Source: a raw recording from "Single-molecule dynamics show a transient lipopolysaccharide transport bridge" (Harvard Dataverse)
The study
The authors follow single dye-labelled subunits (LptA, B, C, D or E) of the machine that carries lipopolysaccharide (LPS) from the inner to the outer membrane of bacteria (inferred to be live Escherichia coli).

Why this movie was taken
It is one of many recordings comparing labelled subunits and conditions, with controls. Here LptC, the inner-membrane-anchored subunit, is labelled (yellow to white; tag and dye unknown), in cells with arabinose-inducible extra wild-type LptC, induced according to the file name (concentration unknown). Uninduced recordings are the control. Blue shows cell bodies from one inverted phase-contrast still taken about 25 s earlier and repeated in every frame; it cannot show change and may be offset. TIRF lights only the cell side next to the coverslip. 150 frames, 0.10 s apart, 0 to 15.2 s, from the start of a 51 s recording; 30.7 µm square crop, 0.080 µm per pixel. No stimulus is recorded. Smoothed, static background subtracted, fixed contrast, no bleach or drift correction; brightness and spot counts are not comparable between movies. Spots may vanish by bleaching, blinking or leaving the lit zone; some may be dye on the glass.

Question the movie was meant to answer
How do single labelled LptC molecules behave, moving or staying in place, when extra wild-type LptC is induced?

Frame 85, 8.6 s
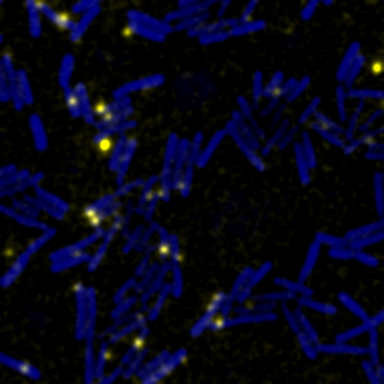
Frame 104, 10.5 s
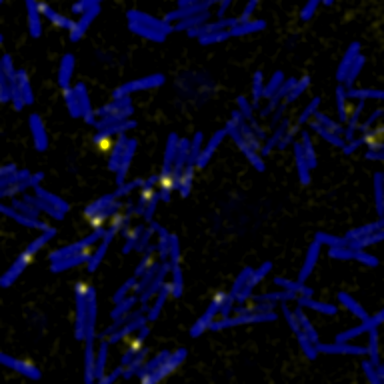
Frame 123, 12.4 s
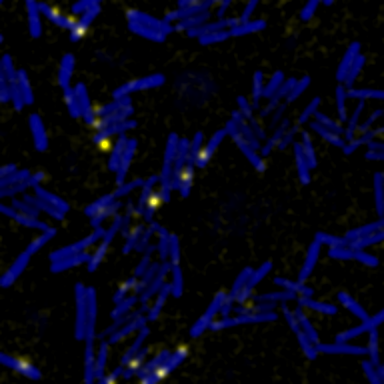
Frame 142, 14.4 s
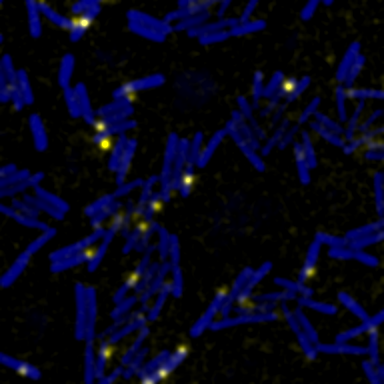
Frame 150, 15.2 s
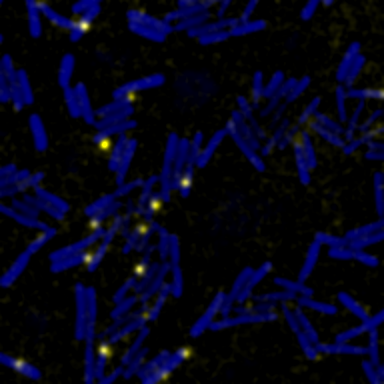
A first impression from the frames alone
LptC appears to occupy one small territory for seconds, move less than 1 µm, then occupy a second territory for seconds. Frames: in the sampled frames from about 8.6 to 11.6 s (possibly from 7.8 s), a spot keeps returning to or staying at one place within roughly 0.3-0.4 µm. By 12.1 s the compact spot is somewhat under 1 µm away by eye, and it stays within about 0.5 µm of there until 15.2 s, with a dim gap near 14.7 s. The earlier notes called this creep followed by a hold, but the first place was itself a long hold. Two seconds-long dwells joined by a short move look more like hopping between capture sites or membrane compartments than like uniformly slow diffusion. Inference: release from one LptB/F/G or bridge site and capture at another is possible. Other copies lay within 1 µm at 7.3-9.1 s, so a swap of molecules is also possible.

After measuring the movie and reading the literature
Apparent LptC hop is probably two different molecules
A glowing protein that seemed to rest in one place and then move to another actually goes completely dark for a moment, and a probably different molecule, perhaps in a neighbouring cell, fades in more than a micrometre away.

LptC is an inner-membrane protein that could be caught at a transport complex, released and caught again. Two long rests joined by a short move would suit that idea. The decisive test, proving one identity across the gap, cannot be run: the two places are never lit together. The tests that can be run mostly go against the hop.

The first rest is real. A spot stays within 0.20 µm rms in frames 76-115, with partial confinement. It then vanishes in one frame. In frame 116 the whole area is at the empty level, whereas a spot smeared along the path would have added about 11,600 units. A faint spot appears in frame 117 at the far side of the second place and brightens over three frames. The displacement is 1.20 µm in 0.3 s, essentially impossible at the measured 0.03-0.05 µm²/s and 0.2% at 0.2. A stuck spot rules out stage movement. The first-stage view skipped the dark frames, so a gap looked like a short move.

Dye loss and arrival of another molecule fit best. Another copy was resolved beside the first spot in frames 76-91. Across six movies, 17 of 148 long-track ends are followed by a new track 0.5-1.4 µm away within 0.5 s, against 20.9 by chance. Abrupt ends (80 of 149) and graded starts (53 of 134) are ordinary here. Brightness suggests different cells: the first spot dims toward x≈149, while the second is brightest at 153.7 and dims on both sides. That is inferred; the phase still cannot settle it. Against this reading, births near this place are uncommon, so an unrelated arrival at this end has only about a 6.5% chance; but the event was picked from 42 ends because it looked like a hop.

The general claim also fails. Two-dwell tracks number 11 of 70, below the 21.2 (free) or 15.3 (rod-confined) that constant diffusion gives; one movie, other3, exceeds the rod-confined figure (4 vs 2.7). Planted cases are all recovered.

A modest side lead remains. Brief still periods occur in 5 of 35 induced and 8 of 21 uninduced unsaturated mobile tracks, with 1.3 and 0.6 expected. Their cause is untested, the simulation is simple, and B's own pause coincides with dimming near a possible cell edge. The source paper's title concerns a transient bridge, but its text could not be opened. Confinement of an inner-membrane protein in E. coli is already known for TonB (PMC5147803).

Verdict: two occupancies seen; a swap of molecules is most likely, about 88%, with bleaching as its probable but untested cause.

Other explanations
1. One molecule released from one site and recaptured at another (first reader), about 3%. For: similar mean amplitudes (172 vs 181); only 6.5% local chance of a coincidental arrival. Against: it must be dark in frame 116, move faster than in either dwell, and probably cross a cell boundary (inferred).
2. One molecule that left the lit zone around the cell and came back, about 5%. For: B fades in. Against: A vanished in one frame from a bright position; same speed problem.
3. One molecule that blinked and moved while dark, about 4%. For: blinking or same-place returns exist here (excess within 0.52 µm, main 9 vs 2.8). Against: same speed problem over 0.2-0.3 s.
4. Drift or stage jump: excluded by the stuck spot.
5. Constant diffusion alone: explains how often two-dwell tracks occur but not this jump.

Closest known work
PMC5147803 (opened, passages) is the nearest paper opened: single-molecule tracking of TonB and FepA in live E. coli; TonB in the inner membrane is confined to about 0.27 µm radius, without change over 10 s. Same: sub-micrometre confinement of an inner-membrane protein, similar in size to dwell A (0.20 µm rms). Differs: other protein; no two-territory hop in the passages read. That study kept signals with single-step bleaching or blinking and modelled cell curvature. Left as new here: nothing established.
PMC12498426 (opened, passages): in-vitro NMR of LptC in LptB2FGC, cites the source paper, calls bridge contacts transient; no live tracking in the passages read.
PMC13742822 (opened, only a short text, no match).
PMC12153297 and PMC5691105 (search abstracts only): immobilisation of flagellar basal bodies in B. subtilis; transient seconds-long stops of GPI-anchored proteins.
PMC10842706: source paper, could not be opened.

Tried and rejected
Against my reading: local chance of an unrelated arrival is only about 6.5%; A and B never overlap in time; the two-cell reading is not confirmed by phase, whose best shift (2,-1) px barely beats none (0.343 vs 0.335); B's linear brightness trend along x is not significant (shift test 0.17), though the two-sided one is.
E also dims with x (rho -0.64).
Processing: the movie is a crop, enlarged 2x, smoothed, clipped at black and white. Clipping could hide a very faint spot in frame 116 but not a spot of A's brightness, still or smeared. The first stage saw only some frames; skipping 116-117 is what made a gap look like a short move. TIRF projection can cause edge dimming and may contribute to B's dim pause.
Drift: rejected (the first fit, a check, started off the spot and was redone). Duplicate frames: none. First cross-movie run crashed, redone.
Still windows: 16 of 78 mobile tracks before removing bright ones (2.7 expected; list), 13 of 56 after (1.9 expected); B is not in that list. The null assumes one D per track and ignores cell edges.
Not possible here: photon-level single-dye test, cell outlines at the time, two-colour partner.

